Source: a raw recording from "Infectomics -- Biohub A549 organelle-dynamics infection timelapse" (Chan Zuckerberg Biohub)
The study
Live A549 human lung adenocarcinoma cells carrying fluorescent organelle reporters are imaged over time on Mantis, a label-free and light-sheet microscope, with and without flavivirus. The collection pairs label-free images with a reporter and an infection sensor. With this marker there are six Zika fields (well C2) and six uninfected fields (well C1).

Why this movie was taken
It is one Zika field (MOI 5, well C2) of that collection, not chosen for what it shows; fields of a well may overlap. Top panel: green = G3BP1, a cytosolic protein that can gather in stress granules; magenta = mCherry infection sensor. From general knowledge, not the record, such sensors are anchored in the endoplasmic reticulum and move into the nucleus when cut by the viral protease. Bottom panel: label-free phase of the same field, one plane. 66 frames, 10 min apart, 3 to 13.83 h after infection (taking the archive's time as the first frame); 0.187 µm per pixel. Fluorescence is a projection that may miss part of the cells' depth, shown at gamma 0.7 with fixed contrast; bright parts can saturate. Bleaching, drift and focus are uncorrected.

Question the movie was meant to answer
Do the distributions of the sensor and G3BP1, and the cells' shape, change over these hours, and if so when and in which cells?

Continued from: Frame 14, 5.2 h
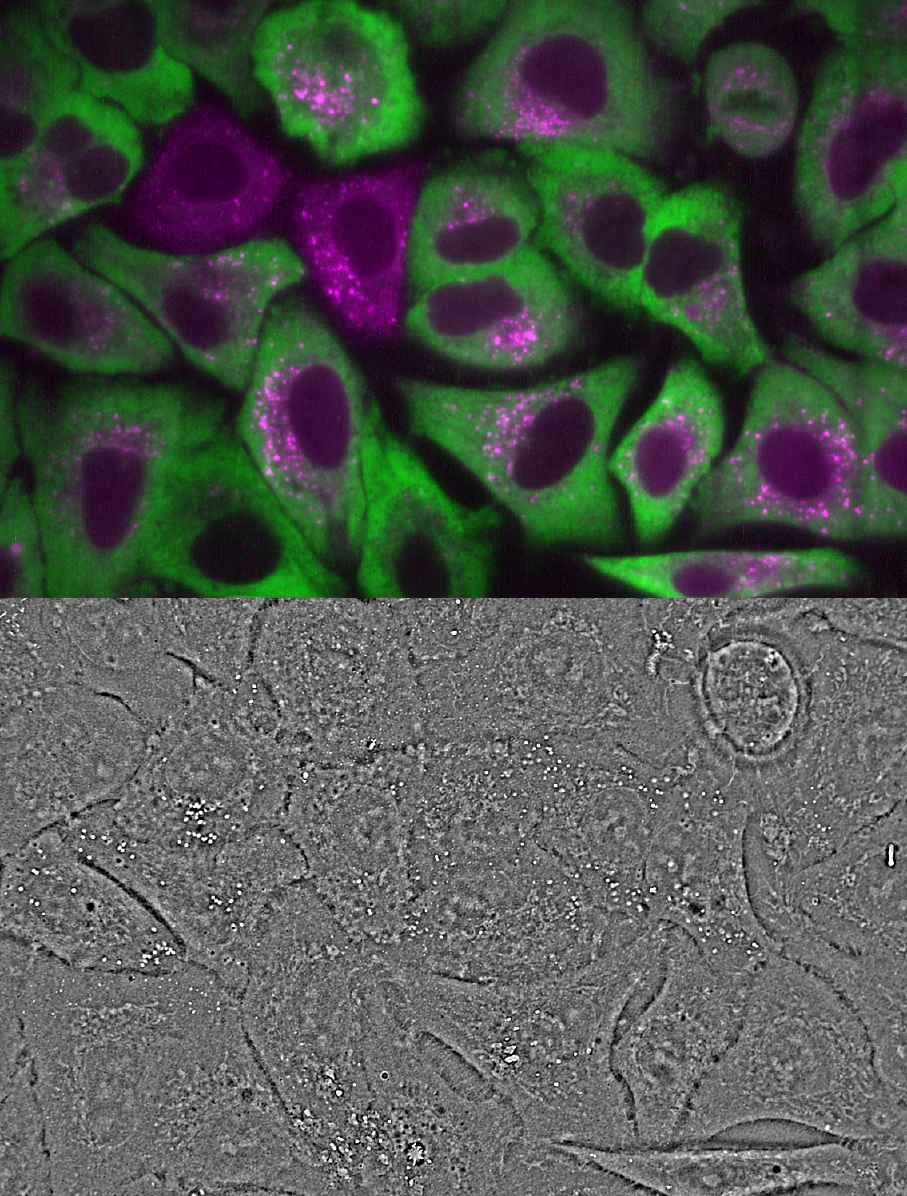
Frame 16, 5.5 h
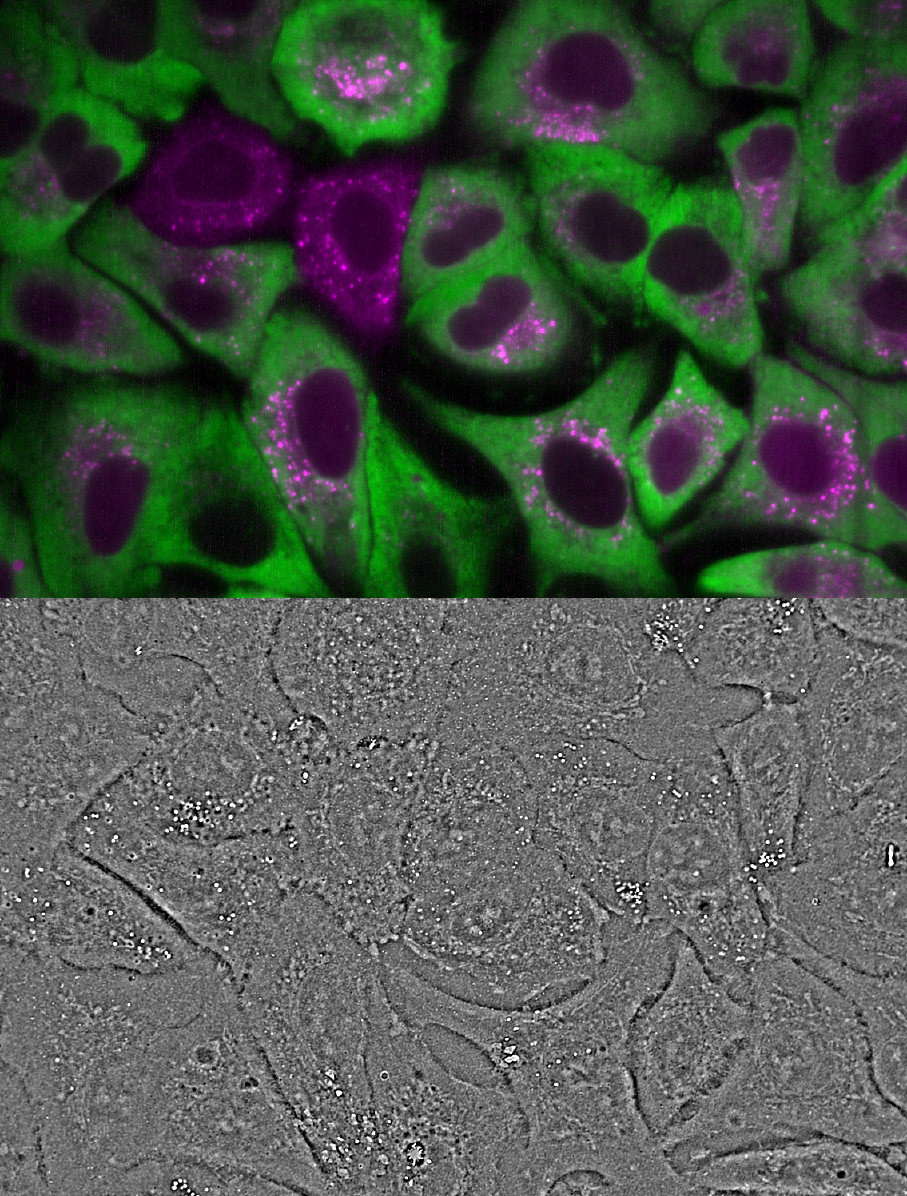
The upper-right cell completes division, confirming that its dark bar was a metaphase-like chromosome plate. By 5.3 h two daughters lie on either side of the former plate, tapering to a narrow junction in phase. Both nuclei already exclude G3BP1. By 5.5 h the lower daughter has stretched from a teardrop into a column, its nucleus near its sister and sensor puncta on the far side, repeating the polarity of earlier pairs within 20 minutes.

The broad cell left of the small polygonal cell turns its intact nucleus through roughly a quarter turn, while its puncta redistribute around the upper and left sides. Dynein or actin forces on the nuclear envelope probably drive this. The older pair's lower nucleus is smooth at 5.3 h but pinched into two lobes by 5.5 h, so its deformation keeps recurring.

G3BP1 stays diffuse, and no nucleus shows a convincing sensor rise.

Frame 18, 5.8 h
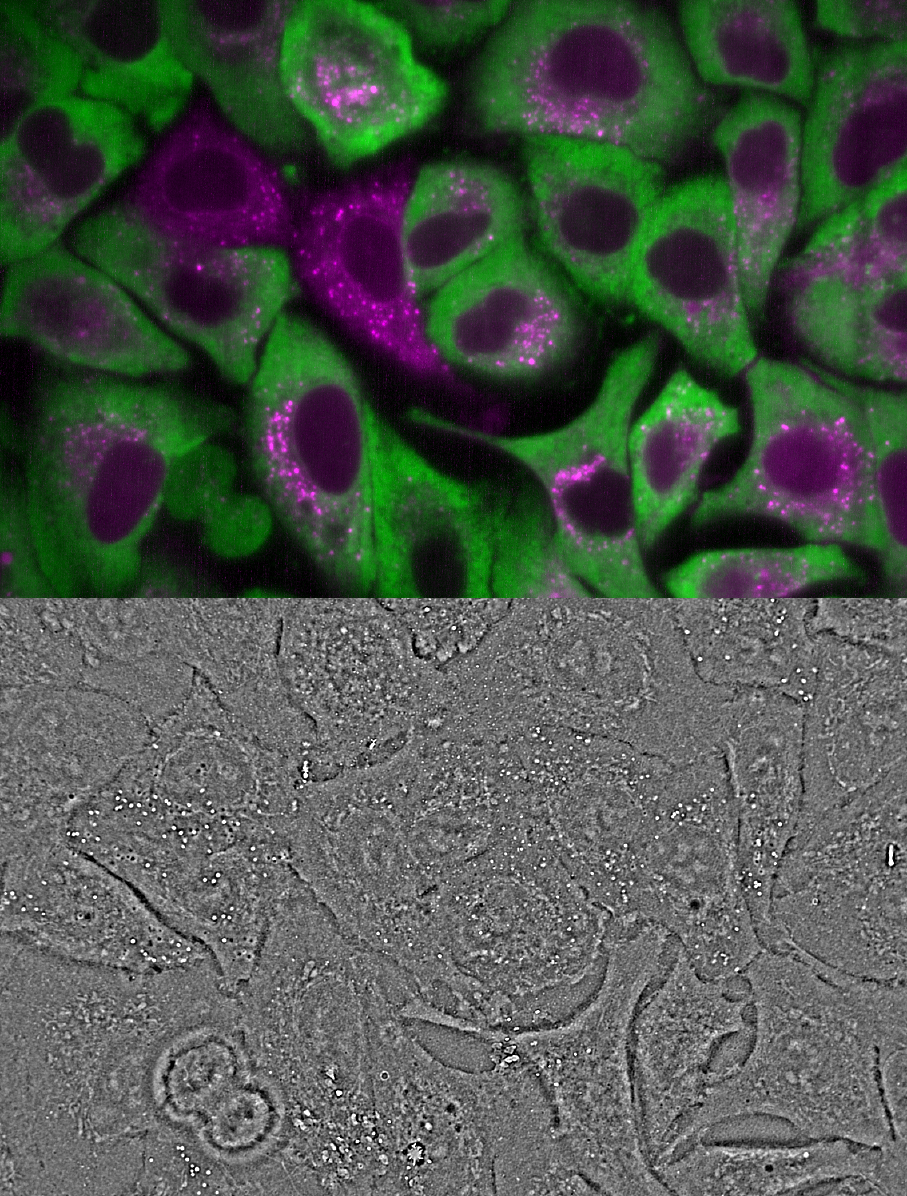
Another cell divides, this time one with almost no visible sensor, so entry into mitosis continues to nearly 6 h after virus exposure. The lower-left cell has a clear nucleus at 5.5 h. By 5.7 h it has narrowed and G3BP1 fills the nuclear area, consistent with envelope breakdown. Ten minutes later it is two rounded lobes joined at a waist in phase, a late cytokinesis shape. The daughters' dimmer G3BP1 probably reflects their rising partly out of the imaged depth rather than protein loss.

The broad cell left of the small polygonal cell draws in its sides. Its puncta shift from an arc around the nucleus to a compact bar on the upper left, and the nucleus shortens and flattens there. Clustered vesicles may be pressing on it, although the shrinking cell body could equally mean that it is preparing to divide.

The sensor-rich, G3BP1-poor cell beside the older pair pushes a thin protrusion into the gap. G3BP1 stays diffuse. Nuclear sensor edges up in two cells that are not dividing, one at far left beside the new pair and one at lower right, by roughly 40% and 20% since 5.5 h, while the older pair's upper nucleus stays flat. The change is still too small to call protease activity.

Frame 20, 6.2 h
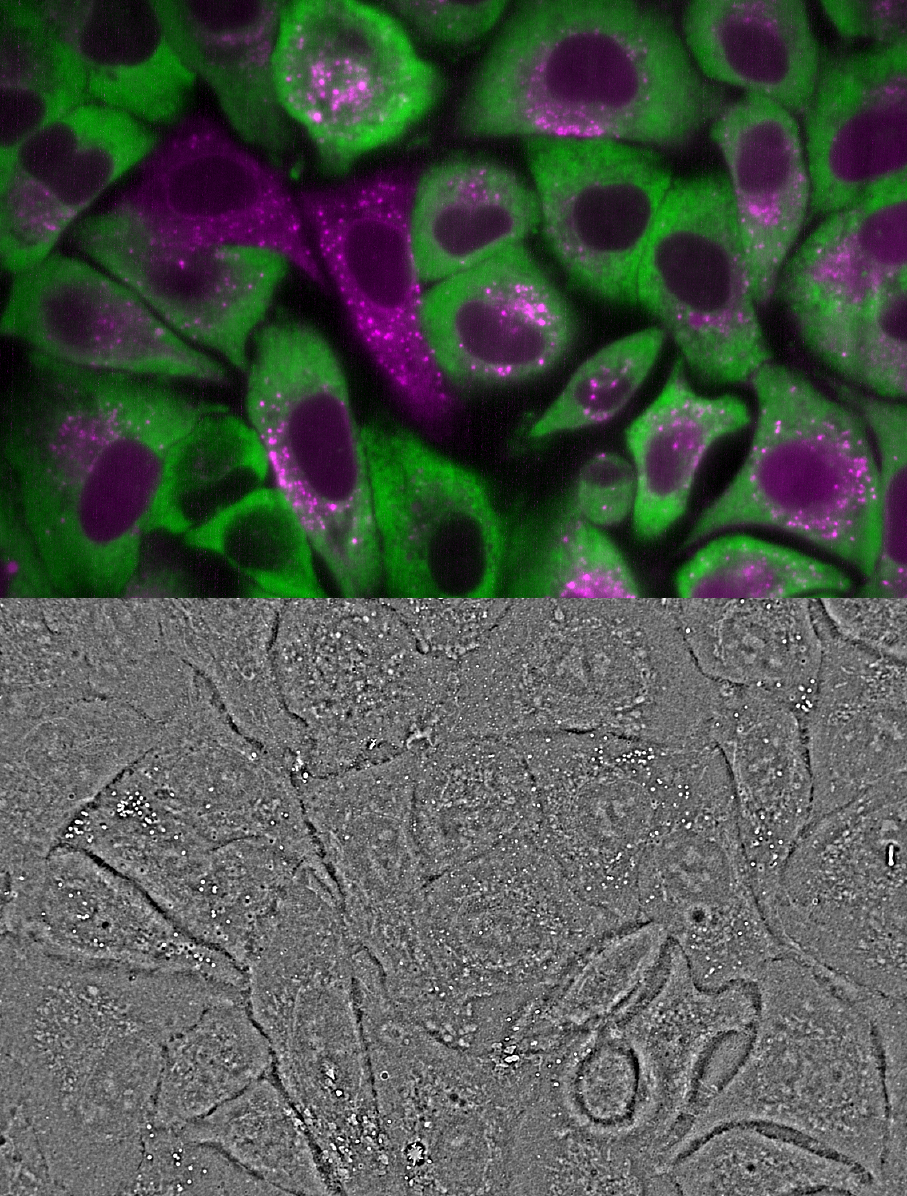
Sensor begins to accumulate in the nuclei of cells that are not dividing, the first change that fits viral protease activity. Between 5.5 and 6.2 h nuclear sensor rises about 1.5-fold in the far-left cell beside the lower-left daughters, in a cell at the upper right edge and in the lower-right cell, while the older pair and the triangular upper cell stay flat. A selective rise in intact interphase nuclei argues against leakage or a field-wide brightness change, though cleavage itself is not measured.

The broad cell left of the small polygonal cell, which is the former migrating cell, turns out to have been entering mitosis, and that explains its narrowing and flattened nucleus at 5.8 h. By 6.0 h it has become a compact teardrop with no clear nucleus, its sensor puncta split into two clusters. Ten minutes later two cells occupy its place, each with a small dark area excluding G3BP1, probably a re-forming nucleus. The upper daughter has already stretched into a spindle with many puncta, while its round sister shows few in this projection.

The lower-left daughters flatten into angular cells with clear nuclei by 6.0 h. Their G3BP1 signal recovers, supporting the view that rounding had lifted them out of the imaged depth. The sensor-rich, G3BP1-poor cell tapers into the gap, and G3BP1 stays diffuse.

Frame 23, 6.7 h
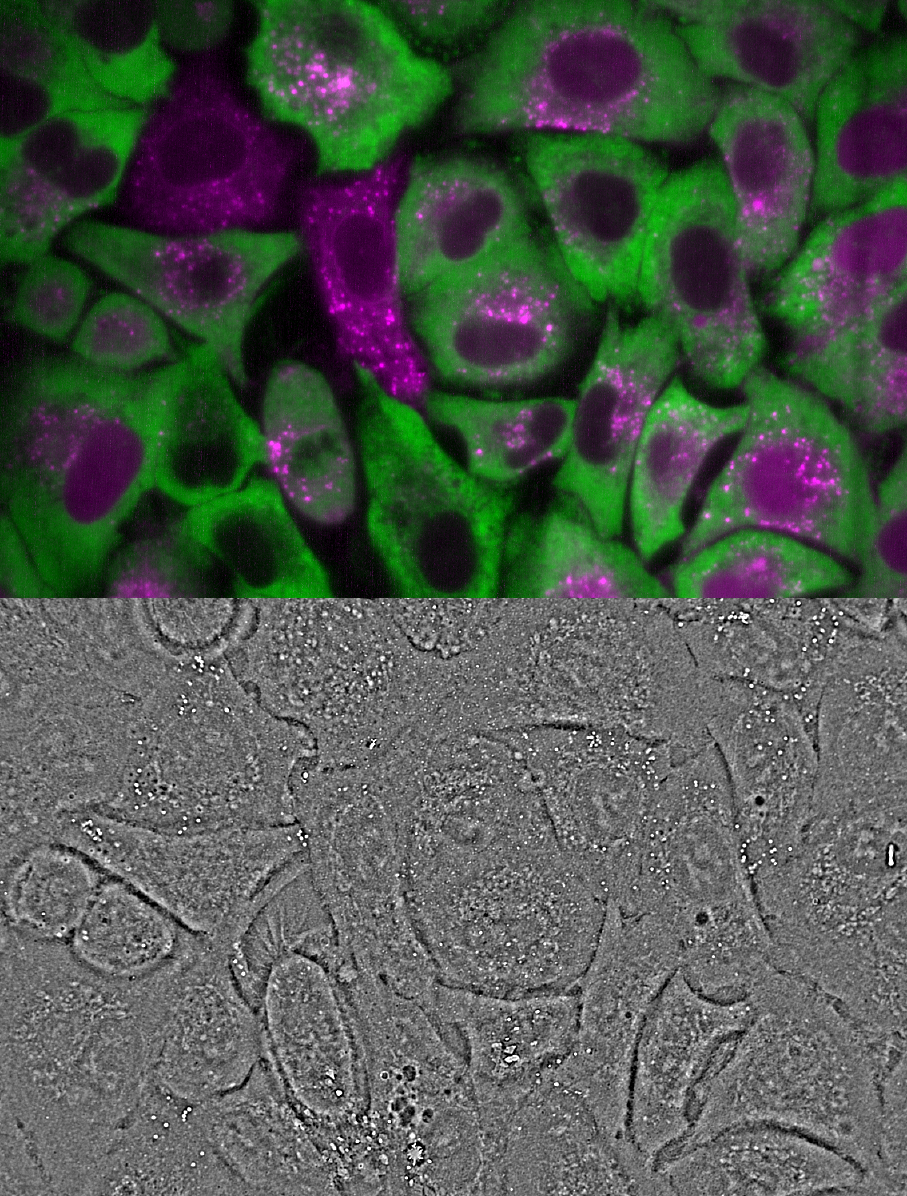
Mitosis continues past 6.5 h while nuclear sensor keeps building in interphase cells. The spindle-shaped cell at the far left becomes a phase-rimmed sphere by 6.5 h and two compact daughters ten minutes later. Their small nuclei already exclude G3BP1, and their faint sensor signal fits trapping during envelope re-formation or overlying cytoplasm, as in earlier newborns. The tall cell left of the sensor-rich, G3BP1-poor cell still has an intact nucleus at 6.5 h. By 6.7 h it has contracted into an oval, leaving a fan of retraction fibres, and G3BP1 surrounds an irregular dark patch, probably condensed chromosomes after envelope breakdown.

The most recent daughters show how depth can mislead: the round sister has a clear cluster of puncta by 6.3 h and many by 6.5 h, so it did inherit vesicles, and puncta counts in any freshly divided cell are unreliable. Both sisters spread and narrow the gap.

Nuclear sensor in the far-left cell beside the lower-left pair and in the upper right-edge cell is now about 1.7 to 1.8 times its 5.5 h level, and the right-edge nucleus is brighter than its own cytoplasm. The lower-right cell's nucleus also brightens further by 6.3 h. These nuclei are intact and undivided, so new cleavage is the likeliest reading. G3BP1 stays diffuse.

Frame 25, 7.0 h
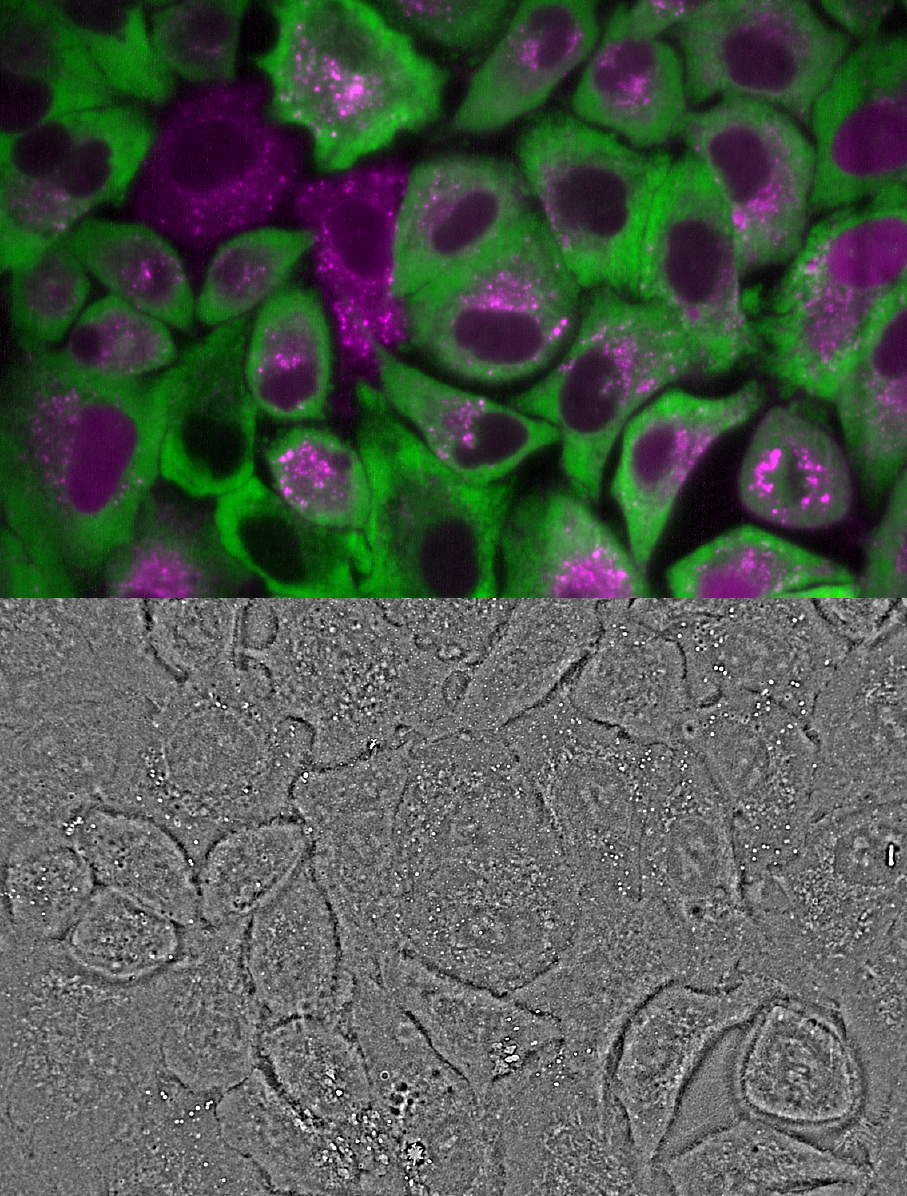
Mitosis becomes more frequent rather than stalling: at least three cells divide and another rounds up. The oval cell with the irregular dark patch has split by 6.8 h, supporting the condensed-chromosome reading. By 7.0 h its upper daughter's nucleus lies toward the sister with puncta behind it, repeating the earlier polarity. The triangular cell above goes from spread to two rounded lobes by 6.8 h, then two re-spreading daughters. The broad upper cell has a full nucleus at 6.7 h, a sphere with a dark chromosome bar at 6.8 h and two daughters at 7.0 h. This is fast for human mitosis, so the stated frame interval deserves checking.

At lower right, the cell whose nuclear sensor has been rising since about 5.8 h narrows, then rounds by 7.0 h. Its chromosomes form a dark patch ringed by puncta, and the nuclear sensor has probably mixed into the cytoplasm. Because that sensor built up before mitosis, the cell was probably already infected, and infection did not prevent mitotic entry.

Two undivided nuclei, at far left and at the upper right edge, now hold just over twice their 5.5 h sensor, which supports continuing cleavage. G3BP1 stays diffuse.

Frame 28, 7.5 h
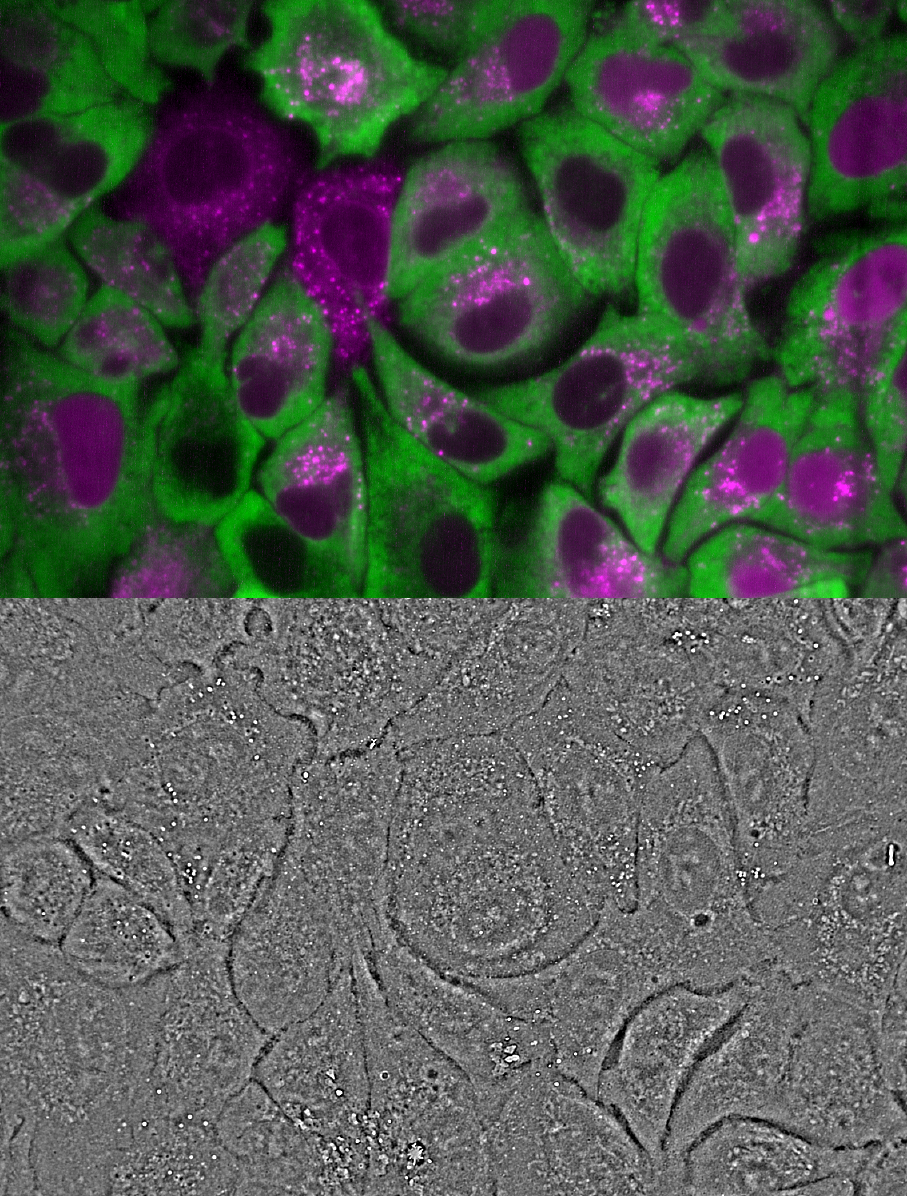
The lower-right cell completes mitosis, and its daughters reload sensor into their nuclei. By 7.2 h the phase-rimmed sphere has become two cells, each with a small nucleus that already contains sensor. By 7.3 h those nuclei are nearly twice as bright as the mother's was at 6.2 h, and they enlarge through 7.5 h while both cells flatten and join neighbours across the former space. Import of the soluble pool released at envelope breakdown would explain the quick reload. The daughters of the broad upper cell also gain nuclear sensor by 7.5 h.

Mitotic exit is not the whole explanation. Between 7.0 and 7.5 h nuclear sensor also rises in cells that do not divide, by about a sixth at far left and at the upper right edge. In the tall cell right of centre, the right-hand daughter of the newer pair, it rises by about 40%. The large right-edge cell above the lower-right daughters holds a strongly loaded nucleus with no further clear change. Viral protease activity and mitotic redistribution therefore probably act together.

In the pair below the sensor-rich, G3BP1-poor cell, the lower daughter now holds its puncta toward its sister and its nucleus away, so mirror-image polarity is not universal. G3BP1 remains diffuse, with no granules.

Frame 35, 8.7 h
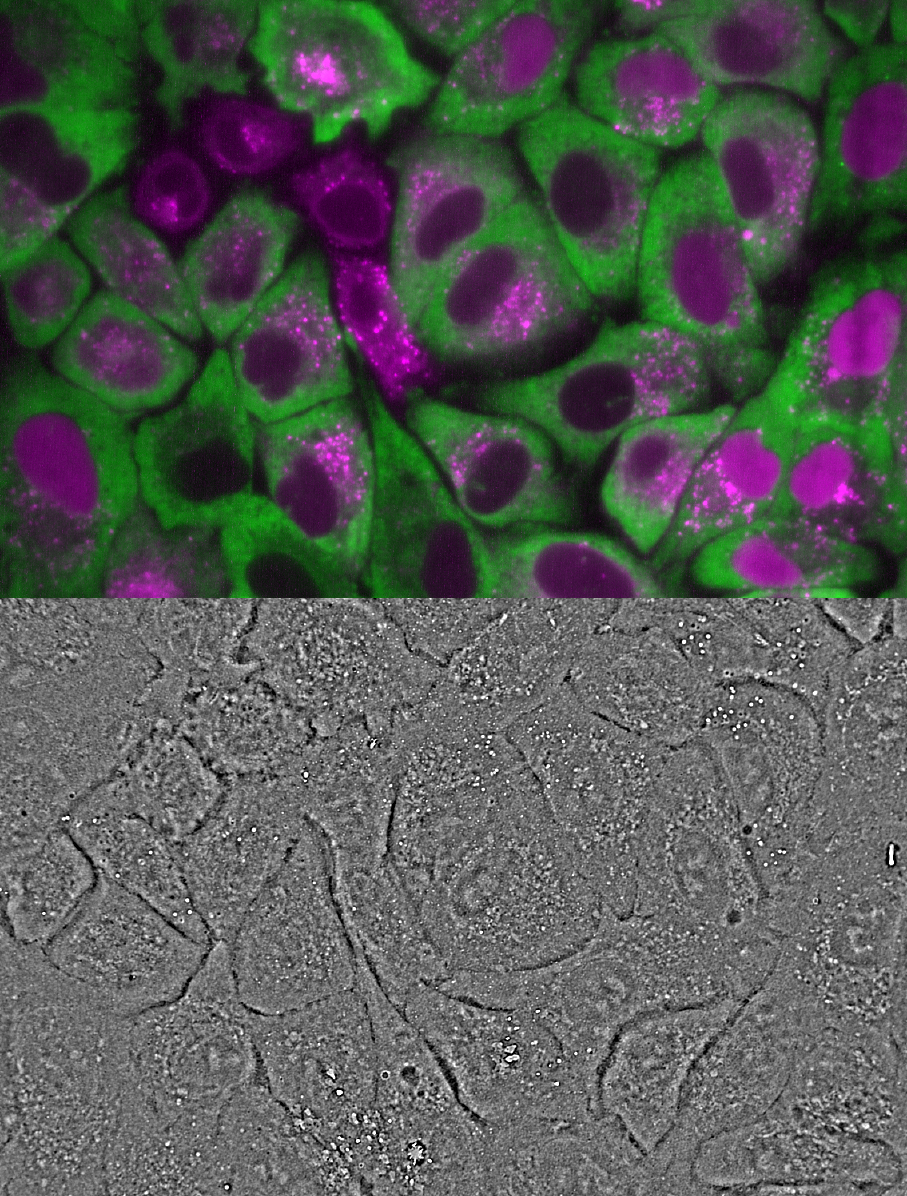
Both sensor-rich, G3BP1-poor cells divide. The one beside the older pair is still an elongated interphase cell at 8.0 h and two compact daughters by 8.3 h. Its neighbour loses its broad nucleus, becomes a phase-rimmed sphere by 8.5 h and two cells by 8.7 h. Several of the newborn nuclei have sensor-bright rims and dimmer interiors, as expected if intact sensor sits in nuclear envelope and endoplasmic reticulum. That fits the assumed anchoring, and shows that mitosis alone need not load nuclei strongly.

Nuclear loading now accelerates in a subset of cells, even after allowing for a field-wide background step at 8.3 h. The two lower-right daughters gain more than half again between 7.5 and 8.7 h, over an hour after division, and a right-edge neighbour above them, not seen to divide, gains nearly half. The tall cell right of centre doubles its nuclear sensor without dividing. Meanwhile the older pair's upper nucleus is unchanged and the triangular upper cell hardly moves. Such a split between cells favours continuing protease cleavage in infected ones, although the lower-right nuclei also look more compact, which would concentrate a soluble pool. G3BP1 stays diffuse.

